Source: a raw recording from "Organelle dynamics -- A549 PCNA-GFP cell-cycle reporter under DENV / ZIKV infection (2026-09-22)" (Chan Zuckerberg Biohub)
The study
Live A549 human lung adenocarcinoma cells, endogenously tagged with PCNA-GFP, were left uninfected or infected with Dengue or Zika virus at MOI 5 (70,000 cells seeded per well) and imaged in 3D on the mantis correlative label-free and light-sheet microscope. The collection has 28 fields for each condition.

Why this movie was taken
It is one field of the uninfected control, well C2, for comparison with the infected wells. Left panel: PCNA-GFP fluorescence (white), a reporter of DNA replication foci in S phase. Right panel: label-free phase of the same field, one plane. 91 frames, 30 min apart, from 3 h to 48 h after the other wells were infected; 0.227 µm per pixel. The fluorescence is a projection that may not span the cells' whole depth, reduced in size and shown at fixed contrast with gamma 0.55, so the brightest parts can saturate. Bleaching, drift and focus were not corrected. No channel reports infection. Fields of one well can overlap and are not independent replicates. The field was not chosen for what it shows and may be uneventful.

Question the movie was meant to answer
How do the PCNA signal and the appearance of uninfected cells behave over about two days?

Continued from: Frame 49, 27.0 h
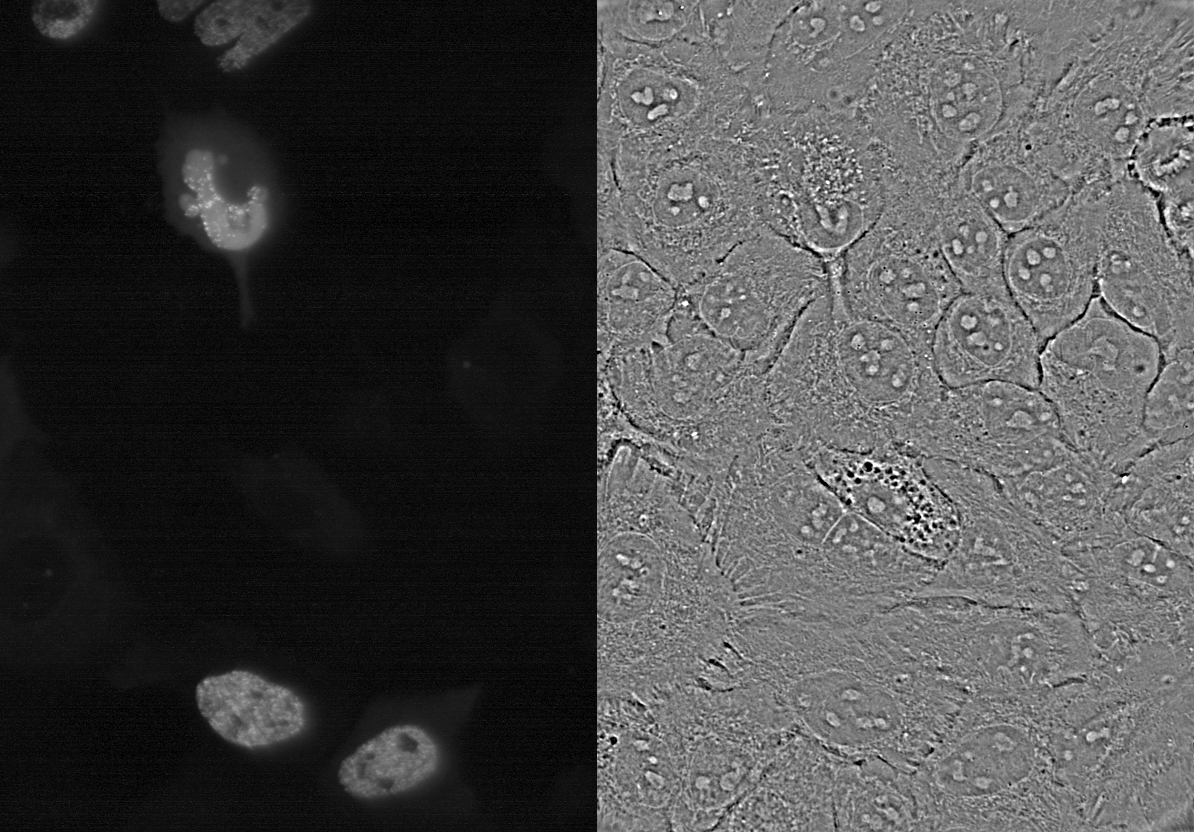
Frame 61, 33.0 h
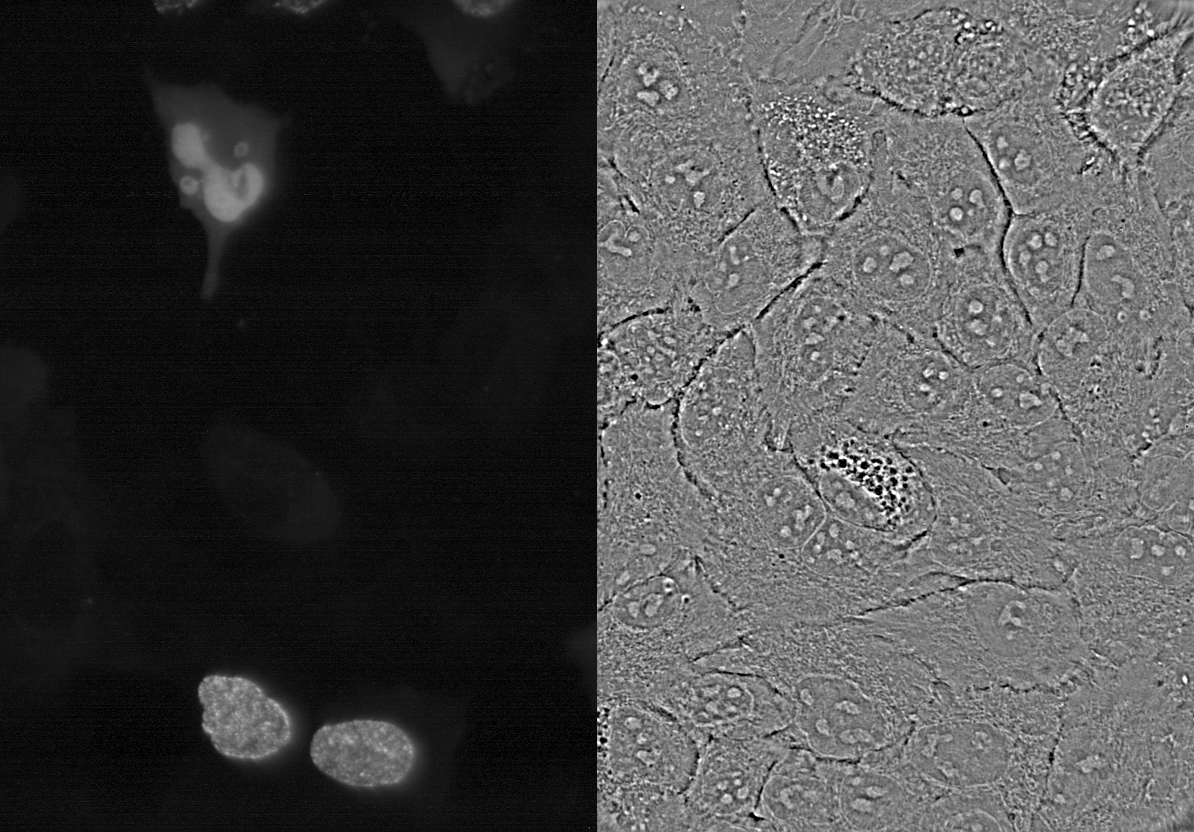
The vesicle-filled cell finally clears its PCNA foci: the bright spots thin out through 30.0 h, and the nucleus is smooth by about 31 h and stays so. Clamps have probably been unloaded after an extremely slow S phase or prolonged repair, giving a G2-like state, though foci alone cannot separate these. Small round PCNA-positive bodies now stand apart from its two main lobes, probably micronuclei or nearly pinched-off lobes, so genome integrity is doubtful.

In the earlier-starting lower cell, brighter foci line the nuclear edge by 32.0 to 33.0 h, suggesting mid-S replication of peripheral heterochromatin. About 16 h after entry, its S phase is unusually slow; replication stress or light exposure are possible causes. Its neighbour's foci become denser while its nucleolar holes fade.

A weakly fluorescent cell retracts into a spindle shape at 29.0 h, with a faint dark central band, probably aligned chromosomes, and apparent daughters respread by 30.0 h. Their dark nuclei favour autofluorescence over PCNA-GFP.

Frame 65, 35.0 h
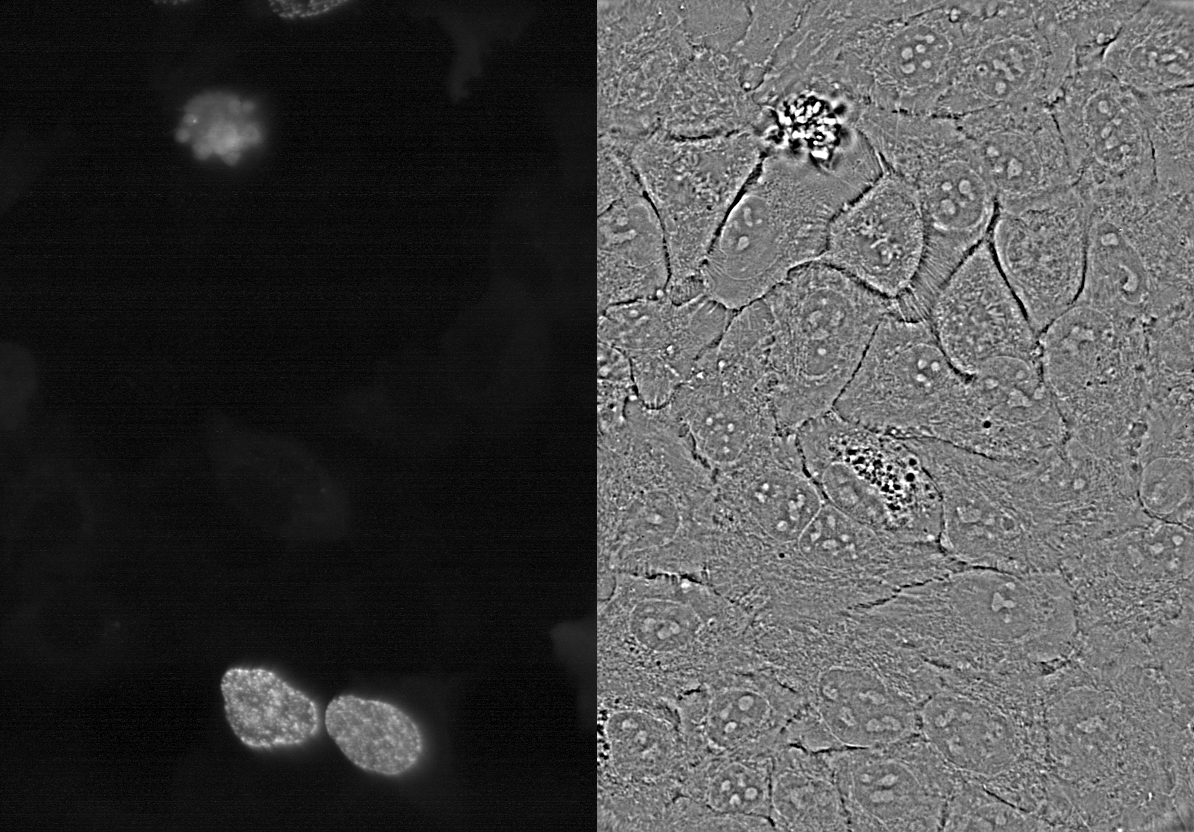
The vesicle-filled cell dies, most probably by apoptosis. Its lobed nucleus is still intact at 33.5 h, but by 34.0 h the body has rounded, PCNA-GFP lies in scattered rods and globules, and one large bright bleb bulges out. By 35.0 h it is a shrunken, blebbing, strongly refractile body. In apoptosis, caspases break down the nucleus and activate ROCK1, whose actomyosin contraction drives blebbing. The collapse starts about 3 h after its foci cleared, so failed mitosis is possible, but no even mitotic PCNA signal is seen. Its long-abnormal nucleus makes unresolved DNA damage a plausible cause, and death here shows that virus is not needed.

Neighbours rearrange: one extends a smooth lamella beneath or beside the corpse by 35.0 h, while nearby cells draw apart, leaving retraction fibres.

The earlier-starting lower cell sharpens into brighter foci on a darker nucleoplasm, supporting mid-S progression about 18 h after entry. Its neighbour keeps denser, finer foci.

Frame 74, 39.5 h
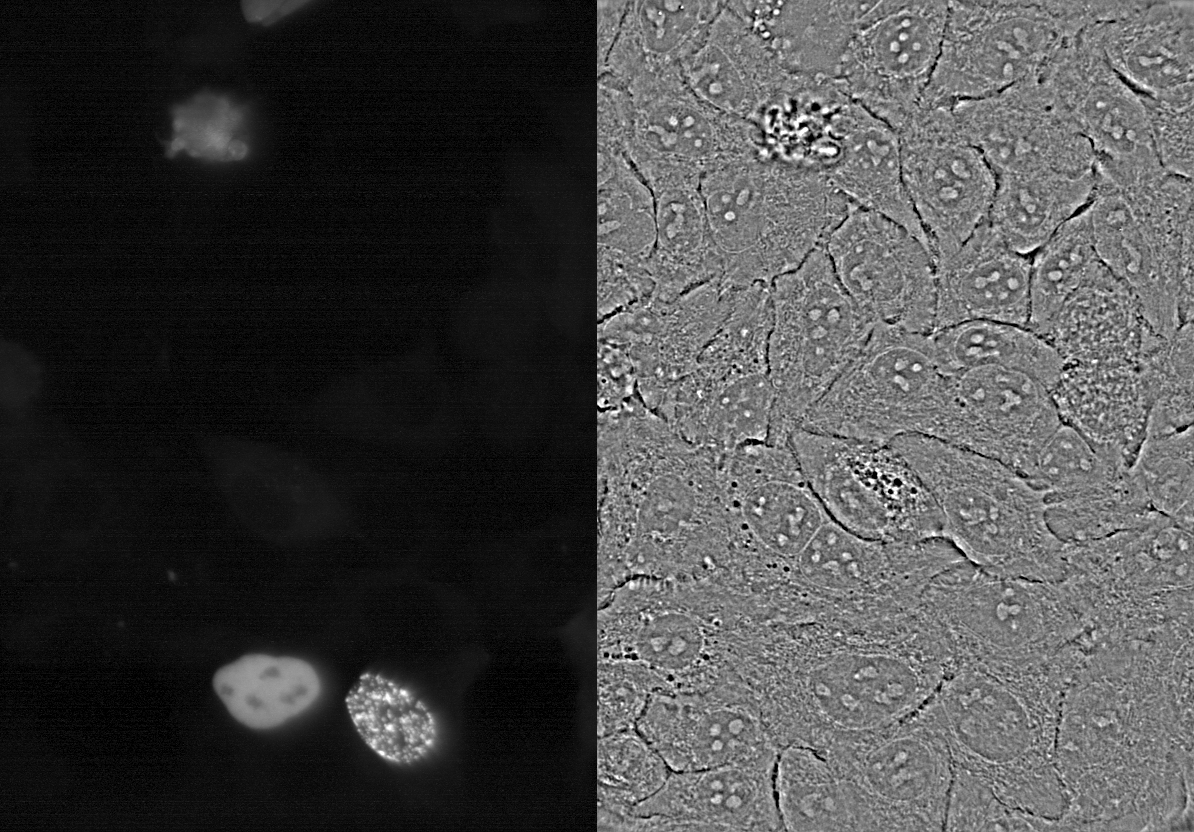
The earlier-starting lower cell finishes S phase. Its PCNA-GFP gathers into large, bright foci on a dark nucleoplasm through 37.5 h. By 38.0 h the nucleus is smooth with clear nucleolar holes and only a few residual spots, almost gone by 39.0 h. As the last forks terminate, unloaded clamps probably refill the nucleoplasm, so this is very likely G2 entry after roughly 21 h in S. The long early phase contrasts with a late phase of only a few hours.

Its neighbour now follows: dense fine foci become coarser and brighter by 39.0 to 39.5 h, about 16 h after entry. The two upper daughters leave S as well, judging from the parts in view: the cleft nucleus is smooth by 36.5 h, about 17 h after entry, and its sister by 37.5 h, about 16.5 h. Slow replication is therefore shared by labelled cells of different lineages, pointing to a common cause such as light exposure, the tagged PCNA or the culture, rather than one damaged family.

The corpse persists, dimmer and with irregular projections, without clear engulfment. Neighbours reseal most of the gaps between them. A weakly labelled cell rounds at 38.5 h, gives two adjacent round cells at 39.0 h and is flat by 39.5 h, very probably a division.

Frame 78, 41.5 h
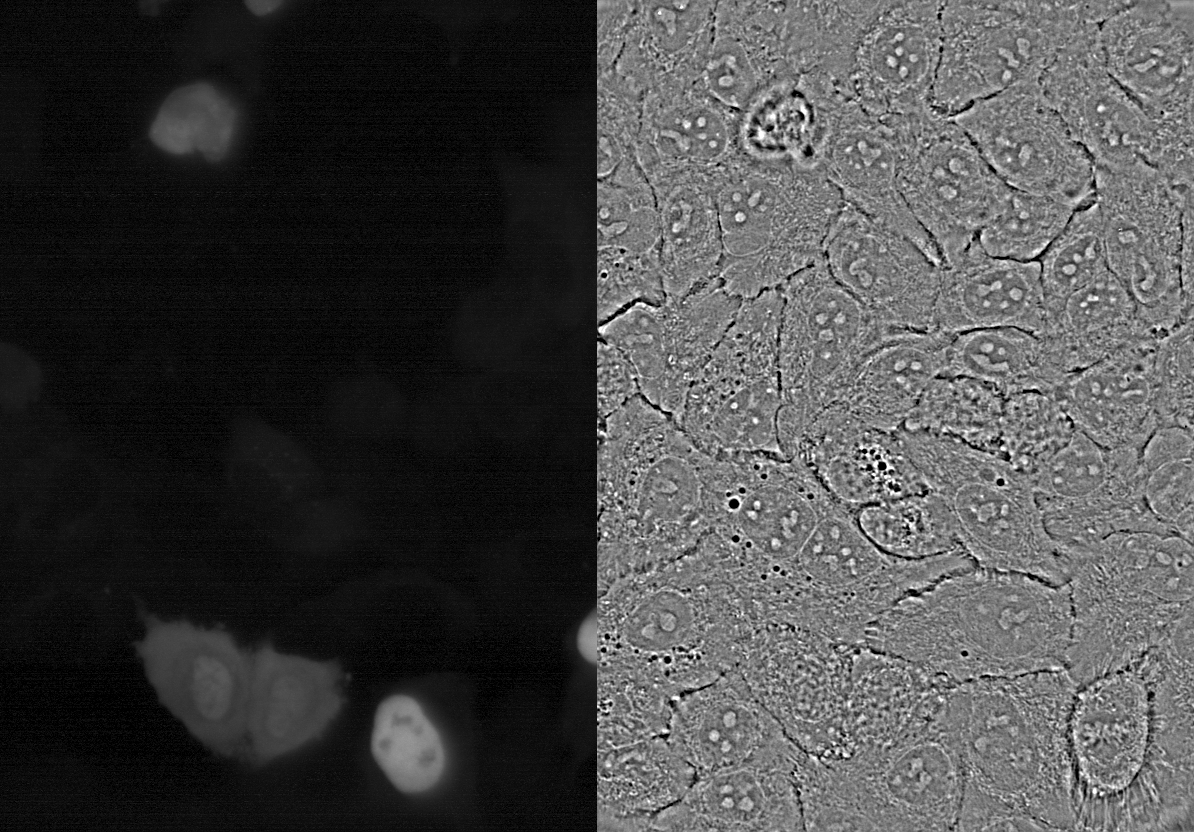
The earlier-starting lower cell divides, confirming that its smooth nucleus was in G2, which lasted only about 2.5 h, much as in HeLa cells (about 2 h; PMC3447815). At 40.5 h its nucleolar holes are gone and PCNA-GFP floods the cytoplasm while the cell is still spread, so the nuclear envelope is probably just becoming permeable. By 41.0 h it has cleaved into two rounded, blebbing daughters, which flatten by 41.5 h with PCNA only slightly concentrated in their nuclei, as import restarts. Its roughly 21 h S phase thus caused no obvious G2 or mitotic delay.

Its neighbour completes S phase about 17.5 h after entry: foci become fewer and larger through 40.5 h, then disperse by 41.0 h except for small residual spots, gone by 41.5 h. It is very likely in G2.

Weakly labelled cells also divide. A vesicle-laden one rounds up at 40.0 h and splits by 40.5 h, apparently sharing vesicles between its daughters; another shows a metaphase-like plate at 41.5 h. Crowding has not yet stopped proliferation. The corpse persists, more compact.

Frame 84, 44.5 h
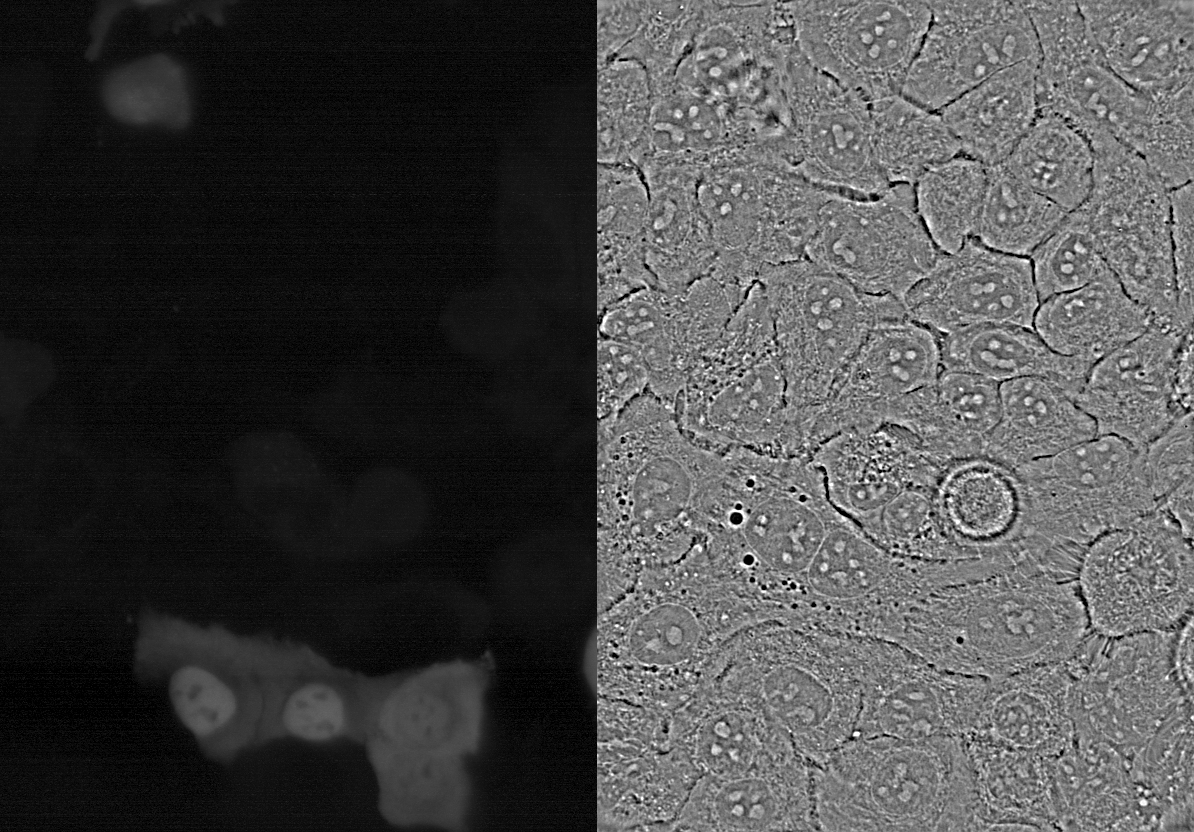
The second slow-replicating lower cell divides, confirming its G2 call. PCNA-GFP is still nuclear at 41.5 h, evenly fills a round cell at 42.0 h after envelope breakdown, and lies in two daughters by 42.5 h. Only about 1 h separates dispersal of the main foci from mitosis, so a roughly 17.5 h S phase again triggers no obvious G2 delay.

The first pair of daughters rebuild nuclear PCNA steadily: the nuclei are nearly twice as bright as the cytoplasm an hour after cleavage and about three times by 44.5 h. They stay smooth with nucleolar holes, as expected in early G1. The newer daughters are slower: about 2 h after cleavage their nuclei barely exceed the cytoplasm. Slower import is possible, but cell thickness also affects this projection.

A further labelled cell, partly in view at the field edge with a smooth bright nucleus, dims abruptly by 44.5 h, probably as its envelope breaks down for mitosis. Weakly labelled neighbours keep entering mitosis: one retracts into a spindle shape at 44.0 h and is round by 44.5 h, while another rounds up on retraction fibres. The corpse loosens from 43.0 h into scattered refractile fragments overlying living cells, probably late apoptotic disintegration; engulfment is not evident.

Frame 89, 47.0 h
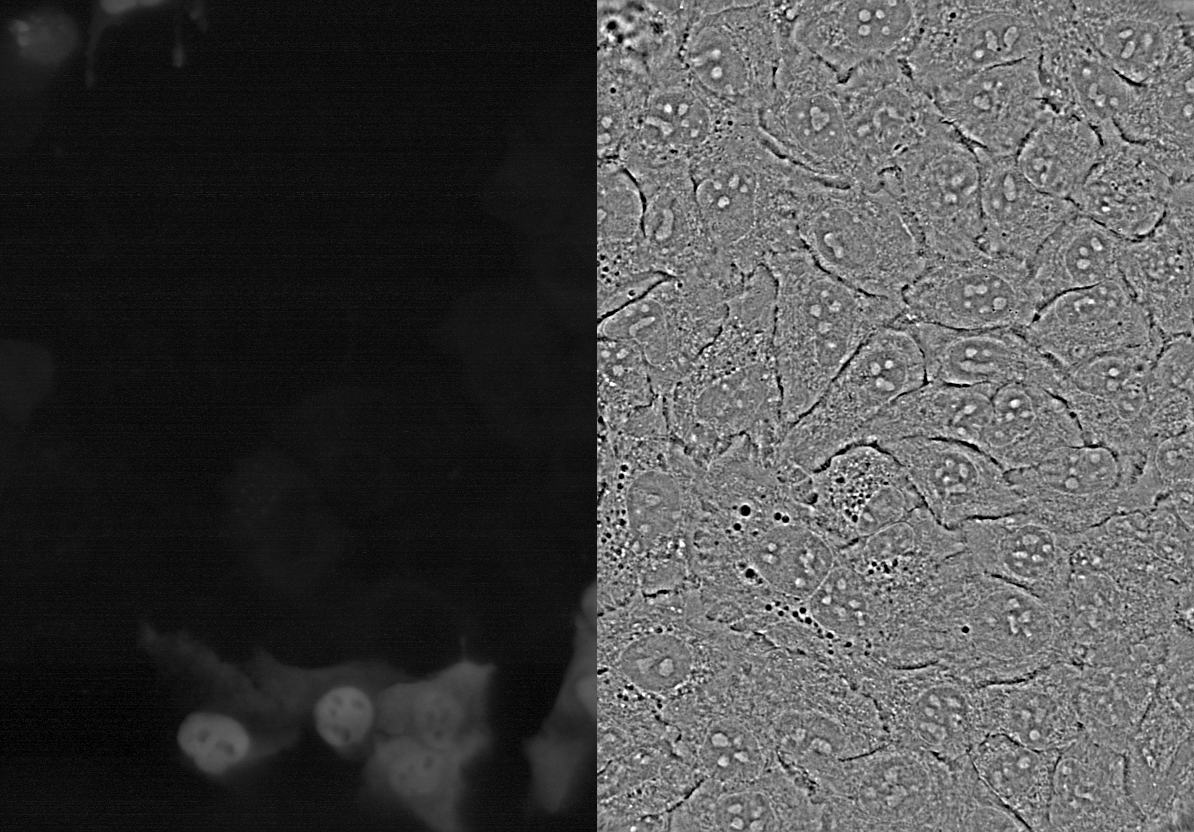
The labelled daughters remain in early G1. The first pair keep smooth nuclear PCNA-GFP with clear nucleolar holes about 6 h after cleavage. No S-phase foci appear, as expected if their G1 resembles the roughly 8.5 to 10 h of the upper daughters. In the younger pair, 4.5 h after division, recovery is uneven: one nucleus is now about 1.7 times as bright as its cytoplasm, while the other barely differs from it. Both cells are compact with bright cytoplasm, and their nuclei are only modestly dimmer than those of the first pair, so thick cytoplasm above and below the nucleus probably accounts for much of the contrast; slow import remains possible.

Another PCNA-positive cell, at the field edge, shows a blebbing margin at 45.0 h, flattens by 45.5 h with signal through its cytoplasm, and spreads in, so it has very probably just divided. Weakly labelled cells keep dividing in the crowded sheet. The round cell beside the vesicle-rich one has split and spread by 45.5 h, as has its neighbour on retraction fibres. A third is round at 45.0 h, blebs at 45.5 h and is flat by 46.0 h.

The corpse's fragments still coincide with PCNA-GFP and shift toward the upper edge, probably carried by moving neighbours, although engulfment cannot be excluded.

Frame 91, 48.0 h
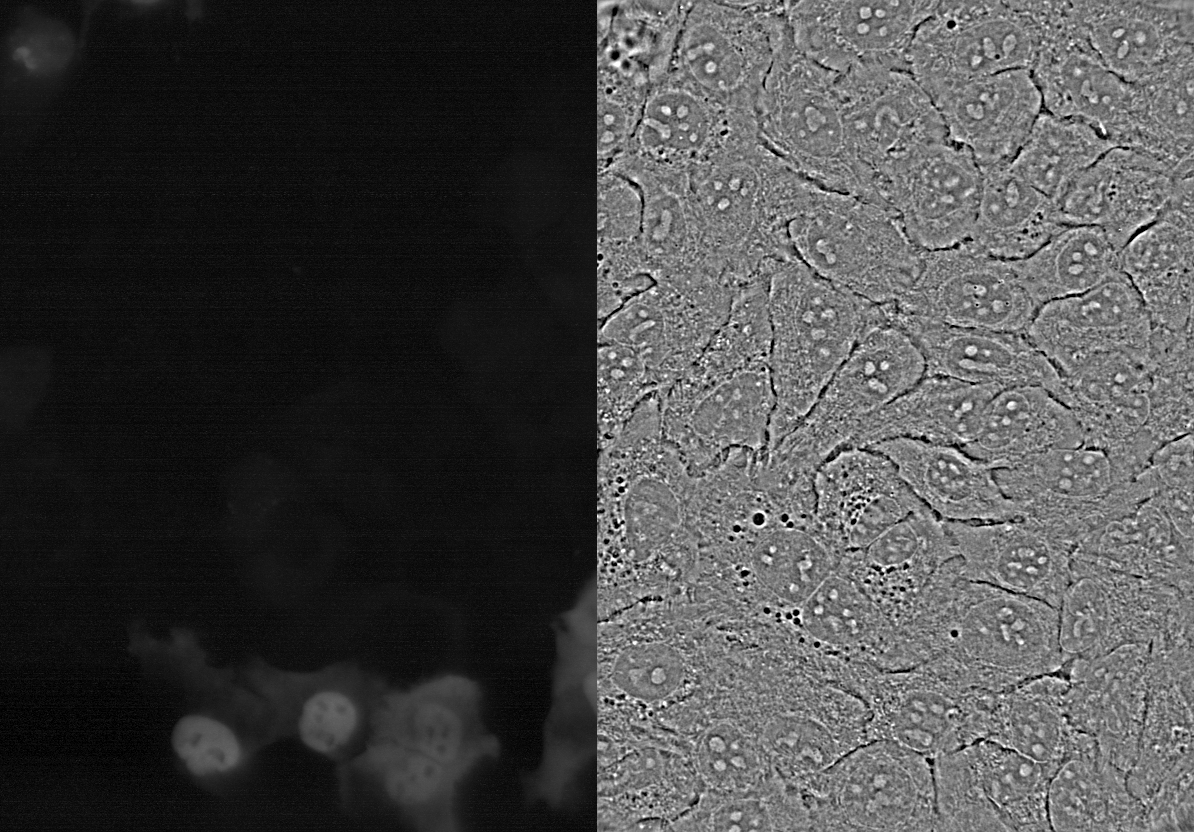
The labelled daughters stay in early G1, now about 7 h and 5.5 h after division: PCNA-GFP is smooth in all four nuclei, with no replication foci. In the younger pair, nucleolar holes show more clearly by 48.0 h, but only one nucleus clearly outshines its cytoplasm, so slow nuclear recovery or thick overlying cytoplasm remain possible in the other. These cells keep remodelling their edges, losing one thin spike while extending a blunt protrusion elsewhere. At the upper edge, another PCNA-positive cell withdraws its thin processes from view. The corpse's fragments persist.

No cell clearly rounds up for mitosis in this hour, too short a gap to claim contact inhibition in the now nearly continuous sheet.

Over two days, uninfected cells thus cycle through smooth and focal PCNA, divide and fill their gaps. Four S phases timed from start to end lasted roughly 16.5 to 21 h, against about 7 h in HeLa cells (PMC3447815), and one abnormal cell died, so neither slow replication nor death alone would indicate infection.

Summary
PCNA clamps gather at replication sites when origins fire and return to the nucleoplasm as replication ends, so PCNA-GFP alternates between smooth and focal. One upper cell, already replicating at 3.0 h, turned smooth by 8.0 h, was mitotic at 10.5 h and had divided by 11.0 h; its daughters, one with a deeply cleft nucleus, formed foci by 19.5 and 21.0 h and lost them by 36.5 and 37.5 h. Two lower cells stayed smooth, very probably in G1, then formed foci by 17.0 and 23.5 h. Fine foci gave way to fewer, larger ones, then dispersed by 38.0 and 41.0 h. After short G2-like periods, two daughters were present by 41.0 and 42.5 h respectively, and all four nuclei remained focus-free at 48.0 h, as expected in early G1. A vesicle-filled cell with a notched nucleus kept granular PCNA until about 31 h and died, probably by apoptosis, by 34.0 h. Meanwhile, weakly labelled or dark cells divided and migrated, turning islands with open substrate into a nearly continuous sheet.

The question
Partly answered. Uninfected cells cycle through smooth, focal and again smooth PCNA, then spread it through the cell at mitosis: the lower cells show this at 12.0 h (smooth), 27.0 h (focal), 41.0 to 41.5 h (one divided, the other smooth) and 42.0 h (mitotic). In phase, cells spread, round up, divide and close gaps, with clear nuclei and nucleoli (3.0 versus 48.0 h). Vesicles, a deformed nucleus and death also occur without virus (3.0, 27.0, 34.0 h). Only a handful of cells report PCNA clearly, so population timing and death rates cannot be estimated, and this field alone cannot show how infection differs.

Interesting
1. Four complete S phases lasted about 21, 17.5, 17 and 16.5 h, mostly with fine foci, and five in two other fields of this well lasted about 12.5 to 16.5 h, against a mean of 7.2 h in HeLa cells (PMC3447815). The two G2 periods that followed in the lower cells, about 2.5 and 1 h, were not prolonged. Slow S thus seems common to these labelled cells, not a fault of one cell; low-dose hydroxyurea likewise prolongs a fine-focus S phase in HeLa (PMC3447815). Light dose, the tagged PCNA or the cell line could be responsible. I am confident of the durations, not the cause. Vary light dose, pulse unimaged and untagged cells with EdU, measure fork speed by DNA fibres and stain for phospho-CHK1.

2. The vesicle-filled cell held granular PCNA for about 28 h, coarsest near 23 h, cleared it, then died about 3 h later with probable micronuclei. That order resembles a very slow S phase, but unresolved DNA damage or failed mitosis could explain the death; the sequence is clear, the cause uncertain. Follow similar cells with histone, 53BP1 and caspase reporters.

3. The first daughters' nuclei were nearly twice as bright as the cytoplasm after an hour and several times brighter by 7 h, whereas in the younger pair, 5.5 h after division, one nucleus reached about 1.8 times and the other barely exceeded it. The younger cells are compact with bright cytoplasm, so thickness is the likeliest cause; poor import or a leaky envelope remain possible. I am confident only of the contrast. Measure nuclear-to-cytoplasmic ratios in the 3D stacks and add an NLS reporter.

